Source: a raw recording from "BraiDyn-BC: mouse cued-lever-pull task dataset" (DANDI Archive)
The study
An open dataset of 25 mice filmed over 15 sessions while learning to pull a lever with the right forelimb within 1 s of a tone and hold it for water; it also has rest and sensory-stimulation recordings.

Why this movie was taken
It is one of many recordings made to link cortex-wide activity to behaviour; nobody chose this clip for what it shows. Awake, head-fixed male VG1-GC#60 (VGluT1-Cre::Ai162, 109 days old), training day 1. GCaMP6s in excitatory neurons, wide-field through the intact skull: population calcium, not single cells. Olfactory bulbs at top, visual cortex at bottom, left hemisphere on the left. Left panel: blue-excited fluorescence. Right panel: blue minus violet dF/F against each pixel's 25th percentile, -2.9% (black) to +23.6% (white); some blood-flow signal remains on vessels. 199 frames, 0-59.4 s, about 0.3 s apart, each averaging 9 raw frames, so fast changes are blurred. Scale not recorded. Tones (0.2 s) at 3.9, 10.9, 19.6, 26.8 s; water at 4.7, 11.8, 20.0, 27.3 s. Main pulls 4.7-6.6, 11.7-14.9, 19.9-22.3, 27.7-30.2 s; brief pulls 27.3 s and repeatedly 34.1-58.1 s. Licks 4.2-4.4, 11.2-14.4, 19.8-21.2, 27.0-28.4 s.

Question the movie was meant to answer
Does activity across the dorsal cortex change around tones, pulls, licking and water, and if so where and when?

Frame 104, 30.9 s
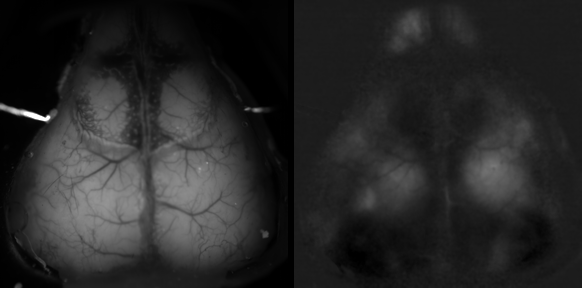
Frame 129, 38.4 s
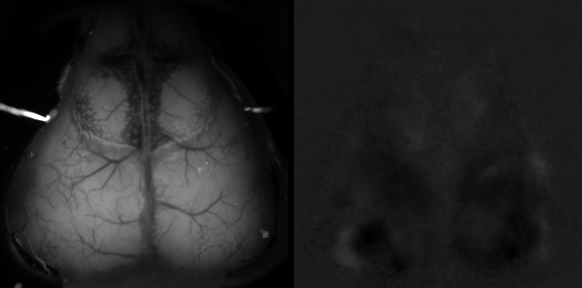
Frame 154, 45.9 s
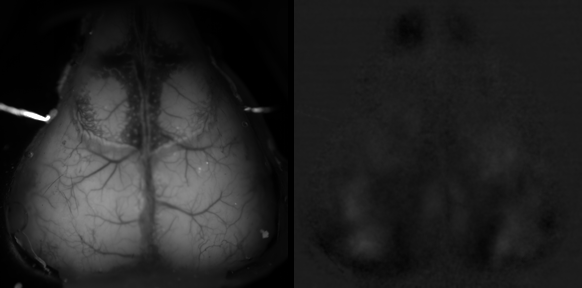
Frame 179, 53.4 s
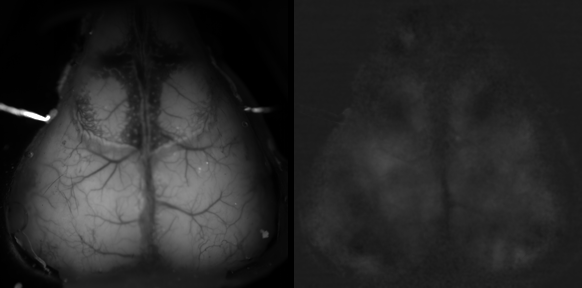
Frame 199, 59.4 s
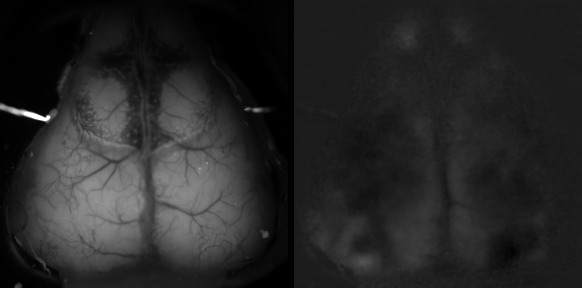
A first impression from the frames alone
Body-sensory cortex switches off as a sharply bounded bilateral unit while posterior cortex fires. Frames: at 39.0, 40.5, 52.5, 55.8 and 57.6 s both body-sensory patches sink below baseline, to the bottom of the scale in places, while posterior cortex rises. The dark fields are close to a negative of the patches that brighten during holding (6.9, 15.0, 30.3 s), including the round right field. The borders are too areal for a global shift. The first 38 s show no dips of this depth there, so a new regime seems to begin after the rewarded trials. Inference: in still, low-arousal periods limb cortex may lose tonic input or be actively inhibited while visual or internal processing dominates. Delayed blood-volume increase could deepen the dips, and the 25th-percentile baseline may include weak movement activity, so below baseline does not prove suppression.

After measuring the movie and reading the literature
Resting body cortex dips between lever pulls
In one mouse, during some still pauses between short lever pulls, the blood-flow-corrected calcium signal in the body-sensation areas of both sides of the cortex fell to its lowest level while visual areas were often brighter, but only the first of four dips keeps its full depth without the blood-flow correction.

Late in this clip, when the mouse makes brief unrewarded pulls, the corrected signal from the cortex representing its limbs and trunk falls to its lowest level in four of the gaps. The first reader saw this correctly: 21 of 199 frames, both hemispheres together, sharp rear and medial edges. Visual cortex is above +1% in 14 of those 21 frames, against a quarter of other late frames, but is near baseline in parts of three runs.

What cuts against it comes from the correction. I rebuilt blue-only fluorescence from the left panel. The 39 s dip is complete in blue, -2.5%, with flat implied violet. The other three are only -0.9 to -1.3% in blue, and with a fitted violet slope they are no deeper than the early clip; with half the violet removed they stay at -1.7 to -2.0%. The fitted slope has an unphysical sign, so the later dips are uncertain rather than refuted. Their violet rise fits falling blood volume at rest (inference). Averaging nine raw frames cannot create dips lasting two seconds, but the percentile baseline, the subtraction and the display floor (28-60% of limb pixels clipped in 7 of 9 sampled dip frames) shape their depth and flat bottoms.

Cause is inferred. Limb signal follows the load sensor in 5 of 5 awake clips (rho 0.72-0.79), so loss of movement-related activity in still pauses is the simplest account. It is incomplete: only 5 of 12 equally still bins hold a dip. Ending just before a pull looked compelling here (4 of 4) but failed on day 6 of the same mouse (0 of 5) and was mixed in other mice (2 of 12, 5 of 15, 5 of 12). I therefore withdraw any general pull-locked exit. A pull during the interval postpones the next tone, which may account for the long tone-free stretch.

The areal dips recur on day 6 (map r 0.81), so they are a feature of this mouse in 2 of 2 awake clips. Three other mice show wider, briefer opposed frames within global swings, and the anaesthetised clip has three.

The source passages report movement-correlated somatosensory activity, not these dips. The nearest opened paper, PMC5883328, already shows limb cortex rising with running while some posterior areas fall. What is left is one mouse's calcium example of the low end. 'Switching off', inhibition and low arousal are untested: no pupil, video or spikes were available.

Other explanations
1. Blood-flow or subtraction artefact: as the whole cause of all 4 dips about 10%; as the main cause of the depth of the last three, about 50%. For: 3 of 4 lose their excess depth with a fitted slope and are -0.9 to -1.3% in blue. Against: the 39 s dip is complete in blue with implied violet near zero, and the areal outline is seen in blue at 39.0-40.5 and, fainter, at 51.9 s.
2. Active suppression, or competition with visual/retrosplenial cortex, or withholding a pull: about 12%. For: stillness is not sufficient (5 of 12 bins); visual is above +1% in 14 of 21 dip frames. Against: visual is near baseline in parts of the dips; the pull-timed exit fails on day 6; sub-baseline calcium cannot show inhibition.
3. Low-arousal network alternation: about 12%; not testable here and overlaps with 2.
4. Drift, bleaching, light change or splicing: under 2%. The left-panel mean stays within 44.3-47.4 and returns to its level; dips reverse within a few frames and are region-bound.

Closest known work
Nearest: PMC5883328 (opened; Shimaoka 2018). Widefield voltage: limb sensorimotor cortex correlates positively with running, while barrel cortex and secondary visual area LM hyperpolarise. Same: area-specific, opposite-signed movement dependence of limb and some posterior areas. Left as new: only a calcium example of the limb area's low end between pulls in one mouse.
PMC10592480 (passages opened; Shahsavarani 2023): after locomotion, low arousal brings frontal fluctuations and weaker anterior-posterior correlation; no limb dip in what I read.
PMC8285666 (passages opened; Esmaeili 2021): orofacial sensorimotor cortex is suppressed, in spikes too, while licking is withheld; cue-evoked, trained and orofacial, not limb.
PMC10120783 (passages opened): S1 most active in steady walking; activity drops below rest on motorised stopping.
PMC7758730 (passages opened): engagement alters 3-6 Hz power most in somatomotor cortex; too fast for this movie.
PMC5328594 (passages opened): spike-triggered spontaneous motifs including hindlimb maps.
PMC6608481 (not available).

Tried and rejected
Exit from the dip at the next pull as a general rule: 4 of 4 here but 0 of 5 on day 6 and 2 of 12 in another mouse. Global regression as evidence of opposition: random pairs reach -0.77. Stillness as sufficient cause: 5 of 12 bins. A blood-volume increase as the deepener: sign is opposite. A sharp new regime: clear in blue only near 39 s; three later dips are 0.2-0.5% below the early blue minimum. A lagged limb-to-visual wave: lag correlations run from -0.41 to +0.13, with no clear peak. Dips confined to this clip: recur on day 6.

